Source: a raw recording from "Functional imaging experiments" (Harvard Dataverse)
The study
Two-photon imaging of one mushroom body output neuron type (MBON03, MBON04 or MBON22) in each of 27 tethered flies, in five 5-min trials: alone, before, during, and 1 h and 2 h after a second fly entered.

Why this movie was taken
It is the fifth trial of one adult female Drosophila, head-fixed on an air-supported ball; the second fly is still in the arena. "Single-housed" is inferred from the label "iso". The fly's first, alone trial is its control. MBON22 (MBON-calyx) neurites express GCaMP6s and tdTomato. Three panels show one single-plane field: top, green, GCaMP6s (calcium); middle, GCaMP6s dF/F, black (0 or less) through purple and orange to pale yellow (1.5 or more), F0 being each pixel's 20th percentile in this movie; bottom, magenta, tdTomato (calcium-insensitive). 0.386 µm/pixel; orientation unknown. 300 frames, 1.00 s apart, each a mean of 8 raw frames, aligned on tdTomato and smoothed. Contrast is set per movie. Focal drift, deformation and bleaching are uncorrected, so changes shared with tdTomato may not be calcium. The authors excluded the first minute because laser onset appeared to affect fluorescence. No timed stimulus; walking and encounters are not shown.

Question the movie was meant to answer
Does calcium in MBON22 neurites change over the trial, when and where, and does tdTomato change with it?

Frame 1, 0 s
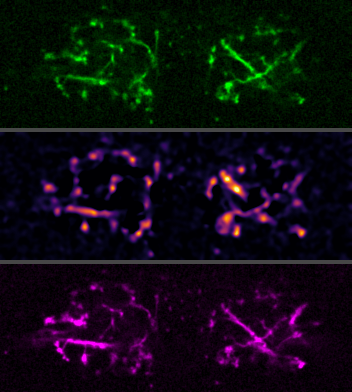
MBON22 is a mushroom body output neuron whose dendrites sample the calyx, where projection neurons deliver odour and other sensory input to Kenyon cells. From other work, Kenyon cells also release transmitter within the calyx, so MBON22 can read their activity there. The two separate arbors are probably those of the left and right calyces. Each has thick, branch-like neurites leading to finer, beaded twigs, cut into fragments because a single optical plane catches only part of a three-dimensional tree. When synaptic input depolarises such neurites, calcium enters, partly through voltage-gated channels, and GCaMP6s brightens; tdTomato reports the same neurites without sensing calcium. The trial asks whether activity shifts in this fly two hours after a companion arrived, although encounters cannot be timed here.

At the start, many neurites on both sides already sit above their own low-end level for this movie: dF/F approaches 1.5 along one thick branch of one arbor and is moderate in scattered beads of both. This could be raised calcium, but one frame shows no direction of change. Laser onset, bleaching or focal position could also raise the opening signal, and tdTomato, which clearly outlines the same trees, must be followed before calling it activity.

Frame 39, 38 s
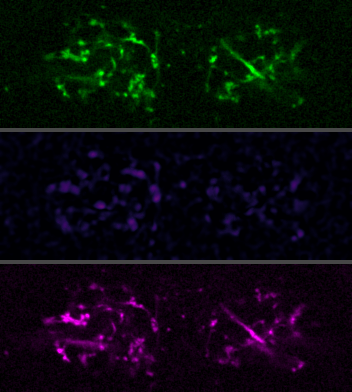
MBON22's GCaMP6s drops as scanning starts and then recovers in both arbors, the one large change here that tdTomato does not share. Across the neurites GCaMP6s falls by nearly 40% within 4 s while tdTomato loses only about 6%; their ratio regains its opening level by about 20 s. Branches and beads of both arbors dip together, so a change of depth cannot explain it. The same fly's alone trial opens with a shallower dip (14% in the ratio, against 34% here), so the effect is tied to scan onset rather than to the companion. The laser might alter the indicator, or heat or light might briefly lower calcium; this movie cannot separate these.

On top of this, the brain already moves through the optical plane. At 17 s both markers weaken in a long neurite of one arbor and a crossing branch in the other, and both are sharp again at 19 s. The fall in dF/F from 25 to 38 s is of the same kind: the two markers dim together along those neurites while other twigs appear, and their ratio hardly changes. The strong opening dF/F was partly depth too, because branches often out of focus would have a low F0.

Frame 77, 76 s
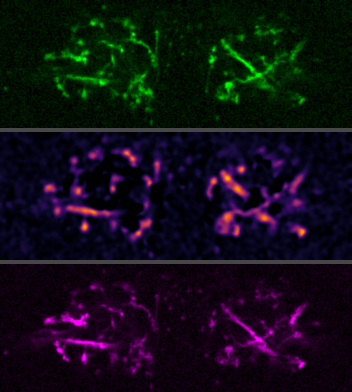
MBON22 shows no distinct calcium event here; its brain swings between two depths, and the apparent surge at 76 s is one of the sharpest of these views. Neurites of one set (the crossing branch, the bead cluster beside it on the arbor's inner edge, and the long neurite opposite) rise in GCaMP6s dF/F at 45 to 46 s, give way to inner beads and loops at 52 to 53 s and again at 59 to 60 s, hold most of 61 to 68 s, vanish at 73 to 75 s and are strong again at 76 s, past the excluded first minute. tdTomato makes the same exchanges. From 70 to 76 s both markers rise by about half in the bead cluster, so their ratio there is unchanged.

Shared calyx input could raise both arbors, but movement of the whole brain would change both together too, so synchrony alone is weak evidence. The fly's own movements might drive this. Beneath the swings, the ratio of GCaMP6s to tdTomato rises by roughly 15% in most neurites between 38 and 76 s. That gradual rise continues the recovery after scan onset, and bleaching of tdTomato could add to it, so it need not be calcium.

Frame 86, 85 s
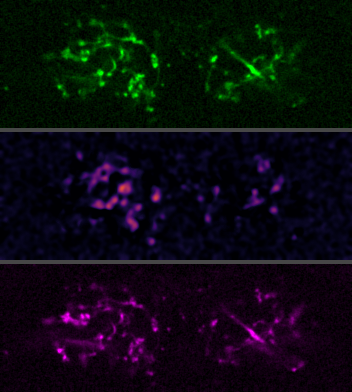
MBON22 is mostly being sampled at a different depth by the end of this interval, and no clear calcium event stands out. GCaMP6s dF/F drops across both arbors at 78 to 79 s, returns at 80 s in almost the same pattern, including the same below-baseline gaps, then weakens at 82 s. By 84 to 85 s other twigs take over: inner beads and fine loops rise in one arbor, with only a few small spots in the other. tdTomato makes the same switch, as the long neurite blurs, the crossing branch is lost and the newly prominent twigs appear.

The repeating pattern suggests that the brain moves between similar positions, perhaps as the fly moves. The inner beads more than double in GCaMP6s between 80 and 85 s, but their tdTomato rises by a similar factor, so nothing is left over that calls for extra calcium. The fewer bright spots in the opposite arbor probably mean that fewer of its twigs lie at this depth. This stretch therefore shows neither a shared rise nor a true calcium fall on the other side.

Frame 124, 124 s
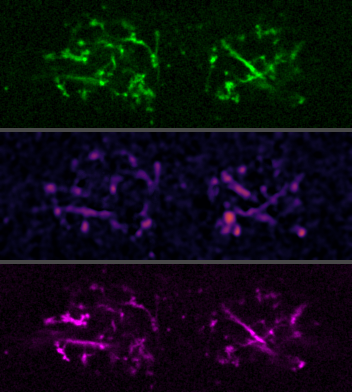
MBON22 shows no clear sustained calcium rise or fall here; its arbors alternate between two recurring sets of neurites as the brain moves through the optical plane. By 91 s the crossing branch and the opposite arbor's long neurite have returned. At 99 s dF/F is weak and spread over parts of both sets, as an intermediate depth would give. The branch set is clear at 105 s and again at 111 s, but between these views the inner beads dominate strongly at 107 to 109 s; they return at 116 to 118 s and briefly at 122 to 123 s before the branches are back at 124 s. tdTomato sharpens and blurs the same long neurite and crossing branch, so most of this is not calcium. The fly's own movements, such as walking or feeding-related ones, might shift its brain this way within seconds.

The inner beads' return at 118 s is weaker than at 85 s in both markers, which again points to depth. Between similar views, activity differs little: the bead cluster beside the crossing branch is slightly higher in dF/F at 124 s than at 91 s, but its tdTomato is higher by a similar amount.

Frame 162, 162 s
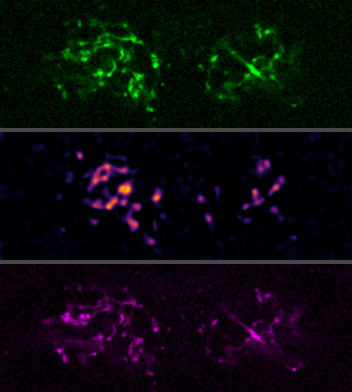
MBON22 shows no calcium decline here; its brain keeps switching depth, and the lower signal in the bead cluster and long neurite at 143 s than at 124 s is part of that movement. Both markers fall by about 30% in the two structures over that span, so GCaMP6s is not dimming on its own. Nor is the fall a smooth one: inner beads take over the plane at 126 to 128 s, 133 to 135 s and near 142 s, with the branch set returning each time between, and the pattern continues to 155 s.

From 149 to 152 s the faint signal outside the neurites drops by more than half in both markers, then recovers abruptly. A loss common to both detectors and to empty tissue is not neural; less stray light is one possible cause, and it lowers dF/F without any calcium change. By 162 s inner beads surge as tdTomato loses the crossing branch, blurs the long neurite and reveals the same inner loops, with some twigs of the other arbor gaining too. Their GCaMP6s and tdTomato rise nearly in proportion, so the surge is best read as depth, and low F0 in usually out-of-focus beads exaggerates it.

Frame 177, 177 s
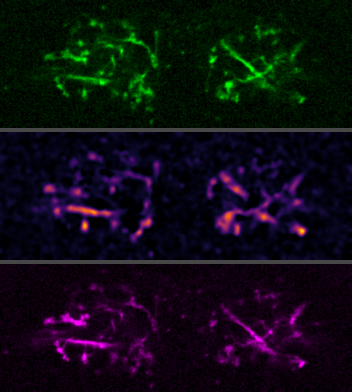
MBON22 shows no clear calcium event here; its arbors swing repeatedly between the two familiar sets of neurites as the brain moves through the optical plane. By 165 s the inner beads have given way to weak, widespread dF/F that includes the crossing branch. The beads partly return at 167 s, fade at 169 s, come back strongly at 172 to 175 s, then yield by 177 s to the long neurite and crossing branch. tdTomato sharpens both of these at 177 s, so their high dF/F need not mean stronger synaptic drive.

Inner-bead dF/F at 172 to 175 s closely matches 162 s in pattern and strength, and the beads' GCaMP6s keeps nearly the same proportion to tdTomato through every swing: depth alone could set that level. The bead cluster beside the crossing branch stands out at 165 s and again at 177 s, but its tdTomato strengthens at both times. Bouts of movement by the fly may drive these shifts, though behaviour is not shown.

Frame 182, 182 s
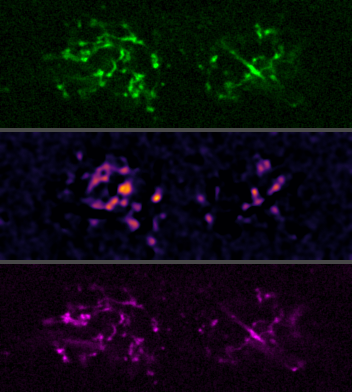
MBON22 again shows no distinct calcium event; its brain moves between the two familiar depths, and this time the intermediate steps are visible. The long neurite, crossing branch and neighbouring bead cluster hold high dF/F to 178 s, then drop within a second to weak signal spread over both sets. Inner beads emerge at 180 s and strengthen to 182 s, with small twigs in the opposite arbor. tdTomato follows the same course: the long neurite blurs, the crossing branch fades, and the inner loops and those twigs come into view.

This graded passage fits continuous movement along the depth axis better than activity handing over from one set of branches to another. The bead cluster outlasts most of its neighbours at 179 s, but its tdTomato also lingers and in nearly the same proportion, so it probably just leaves the plane a little later. Inner-bead dF/F again peaks close to its earlier level, as depth alone would predict. Why the brain moves, perhaps because the fly does, is not shown.

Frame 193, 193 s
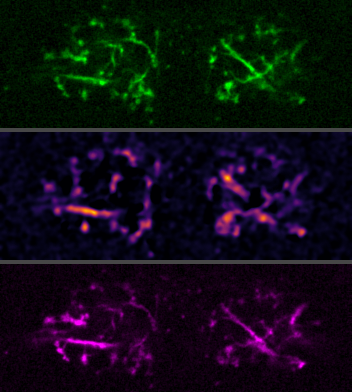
MBON22 shows no clear calcium event here; its brain hovers near the inner-bead depth until 189 s, then jumps within a second to the depth of the long neurite and crossing branch. In the hovering phase, inner-bead dF/F eases at 184 to 186 s, peaks at 187 s somewhat above its 182 s level, and eases again by 189 s. Twigs in the opposite arbor follow it. tdTomato in the same beads also peaks at 187 s, and its ratio to GCaMP6s is nearly unchanged, so a small depth shift explains the peak without added calcium.

At 190 s the long neurite, crossing branch and bead cluster have all returned, in both arbors at once. They weaken over the next two seconds, with the long neurite fading faster than the opposite branches at 191 s and signal spread over both sets by 192 s, and are stronger than before at 193 s. tdTomato takes the same steps, including the faster fading of the long neurite. That small mismatch fits a slight tilt or differing depths better than uneven synaptic drive.

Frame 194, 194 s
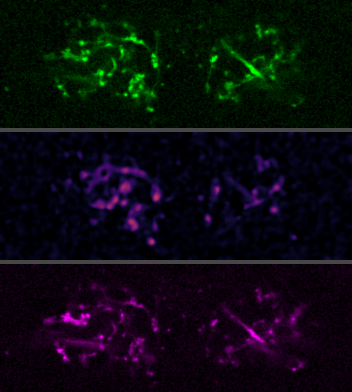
MBON22 shows no clear calcium event here; its brain most likely moved back to the inner-bead depth within a second. GCaMP6s dF/F in the long neurite, which was high, falls to about baseline, while the loops and beads of the same arbor rise to a moderate level. tdTomato makes the same exchange: the long neurite blurs as those loops sharpen.

In the opposite arbor, the crossing branch weakens in both markers. The thick neurite it meets loses signal near its outer end and sharpens near the crossing, filling in a stretch that was below baseline. Such opposite changes along one neurite, matched by tdTomato, fit a sloping process sliding through the plane better than local synaptic drive. The neighbouring bead cluster falls to near baseline, but its GCaMP6s and tdTomato both drop by about half, so depth accounts for its loss as well.

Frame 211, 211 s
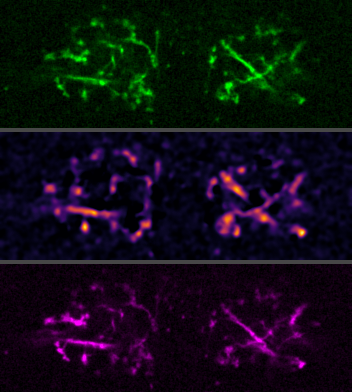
MBON22 shows no calcium rise that tdTomato does not share; the bright view at 211 s is the sharpest of another series of depth swings. After inner beads at 195 s, the long neurite and crossing branch are back by 197 s and are stronger at 202 s, dF/F weakens and spreads over both sets by 203 s, inner beads dominate at 204 to 205 s, and the branch set returns by 207 to 208 s. tdTomato follows these switches.

From 208 to 211 s the branch set does not simply climb. It fades through a mixed view at 210 s, when inner beads reappear, and then returns within a second. At 211 s GCaMP6s is about a third above its 208 s level in the long neurite and about a fifth higher in the opposite bead cluster, with a smaller gain in the thick neurite. tdTomato rises by nearly the same fraction in each, so better focus explains the gain. Faint signal outside the neurites also rises in both markers. Stronger shared calyx input would brighten GCaMP6s relative to tdTomato, and this did not happen.

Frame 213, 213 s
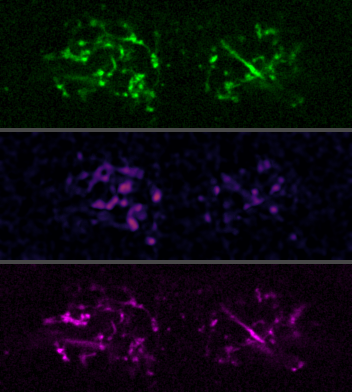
MBON22's brain moves back to the inner-bead depth within a second and takes most of the branch set out of the plane. At 212 s GCaMP6s dF/F in the long neurite and crossing branch collapses to near baseline while weak signal spreads over both arbors; by 213 s the inner beads and loops have strengthened to a moderate level, with only small spots opposite. tdTomato makes the same exchange: the long neurite blurs, the crossing branch disappears and the thick neurite sharpens near the crossing.

The bead cluster beside the crossing branch loses nearly all its dF/F, and GCaMP6s and tdTomato there both fall by about half, keeping their proportion. A very small or brief calcium change could still hide in this, but none is needed: a fall in calcium would dim GCaMP6s and spare tdTomato. Both arbors change together, as expected if the whole brain shifts rather than one calyx losing its input.

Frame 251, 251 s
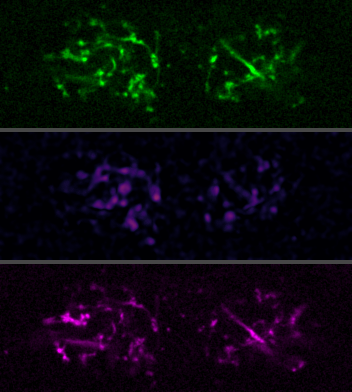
MBON22 shows no clear calcium event here; its brain visits the inner-bead depth repeatedly, with one spell at the branch set between. Inner-bead dF/F reaches the top of the scale at 218 to 220 s, dips at 222 s, is nearly as high at 225 to 226 s and, after a mixed view at 228 to 230 s, returns at 232 to 233 s. tdTomato loses most of the long neurite and reveals the inner loops each time. The beads' GCaMP6s keeps its proportion to tdTomato to within several per cent, so low F0 in these often out-of-focus beads, rather than extra calcium, probably makes this phase look so bright.

From 234 to 238 s the long neurite and the opposite arbor's bead cluster dominate, and tdTomato sharpens the long neurite too. The inner beads are back within two seconds, at 240 s, and again at 247 to 248 s, with weak dF/F over both sets between and at 251 s. Compared with 213 s, several inner beads are slightly lower and the opposite bead cluster slightly higher at 251 s, and tdTomato differs in the same directions, as a slightly different depth would give.

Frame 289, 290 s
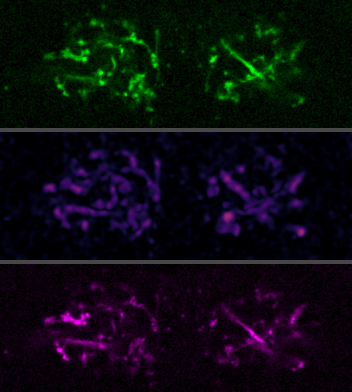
MBON22 shows no clear calcium event in this stretch either, as its brain keeps cycling through the plane. The long neurite, crossing branch and neighbouring bead cluster dominate GCaMP6s dF/F at 257 and 276 s, inner beads take over at 264 s and more strongly at 284 s, and weak signal spreads over both sets at 270 s. tdTomato again sharpens the long neurite with the branch set and blurs it with the inner beads. Between the two branch-set views, the long neurite is higher at 276 s but the opposite thick neurite is higher at 257 s; a changing tilt fits that better than shared calyx input.

At 290 s both sets share moderate dF/F, much as at 270 s but slightly higher in several neurites of both arbors. GCaMP6s is about 10% higher and tdTomato about 5% higher, leaving a difference of the same order as the scatter between frames. Part of it is also a slow upward creep in the ratio of the two markers, as tdTomato fades faster than GCaMP6s. Near the trial's end, recurring movement remains the best-supported cause of most changes; smaller calcium fluctuations are not excluded.

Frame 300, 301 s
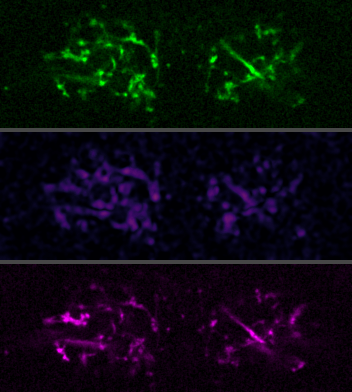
MBON22 ends the trial without a clear calcium event, while its brain keeps moving through the plane within a few seconds. GCaMP6s dF/F weakens across both sets of neurites by 292 s, passes to the inner beads at 294 s, spreads again at 296 s, returns to the beads more strongly at 297 s, and jumps to the long neurite and opposite bead cluster at 299 s. tdTomato blurs the long neurite with the beads and sharpens it at 299 s.

By 301 s weak dF/F covers both sets, lower than at 290 s in several neurites, but tdTomato is lower too in most of the branch set, so a calcium fall is not established. Because each frame averages about a second, such mixed views could blend rapid movements between depths. Head-muscle contractions could drive this motion. After the first minute no rise or fall in GCaMP6s stands clearly apart from tdTomato; only a slow increase in their ratio remains. Since GCaMP6s itself is nearly as bright as at 60 to 80 s while tdTomato has lost about a fifth, and the alone trial drifts in the same way, bleaching is a likelier cause than growing MBON22 activity.

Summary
MBON22 dendrites probably read Kenyon cell and other calycal activity; excitatory input should raise calcium and brighten GCaMP6s, while tdTomato reports only which neurites are in the plane. In two arbors, probably the left and right calyces, GCaMP6s fell by nearly 40% within 4 s of scan onset with tdTomato almost steady, and its ratio to tdTomato recovered by about 20 s. The alone trial shows a shallower dip, so this follows the scan, not the companion. Otherwise brain movement dominated. The plane swung, often within a second, between a branch set (long neurite, crossing branch, bead cluster; 76, 178, 193, 211 s) and an inner-bead set (85, 162, 187, 219, 248 s), with mixed views such as 210 and 301 s. tdTomato made the same exchanges nearly in proportion. From 149 to 152 s background fell in both markers, which is not neural. No calcium event stood out after the first minute.

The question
The movie answers mostly in the negative. GCaMP6s changes repeatedly in both arbors, but tdTomato changes with it: from 124 to 143 s both fall by about 30% in the bead cluster, and from 208 to 211 s both rise by about a third in the long neurite. Once depth is estimated from tdTomato and slow drift removed, the marker ratio averaged over each arbor varies by about 2%, no more than in the alone trial. The ratio does creep upward after the first minute, but because tdTomato fades while GCaMP6s stays nearly constant; the alone trial does the same. Only the onset dip separates the markers clearly. Brief or local calcium changes of a few per cent are not excluded, and without behaviour no change can be tied to company.

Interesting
1. Neurites differ two- to three-fold in marker balance throughout. Bead clusters facing the other arbor and the inner beads are rich in GCaMP6s, the long neurite and some outer neurites in tdTomato. This could mean regional resting calcium, uneven reporter distribution or other labelled cells. The pattern is fairly certain, its cause unknown. Volumetric ratio imaging, calcium-free saline and calcium saturation would separate these.

2. The brain returns to similar depths, and both arbors shift together with no lag at one-second resolution, so it moves nearly as one piece, with slight tilts such as at 191 s. Head muscles, feeding movements or walking could drive this. Movement is very likely, its source a guess. Fast volumetric imaging with proboscis and leg video, then muscle immobilisation, would test it.

3. The scan-onset dip appears in all five trials of this fly and is deepest here (34% in the ratio, against 9 to 19%). It could be an effect of the laser on the indicator, or a calcium fall caused by light or heat. That it follows scan onset is fairly certain; its cause and its greater depth here are not. Varying laser power, wavelength and dark intervals, in intact flies and with a calcium-insensitive green protein, would test this.

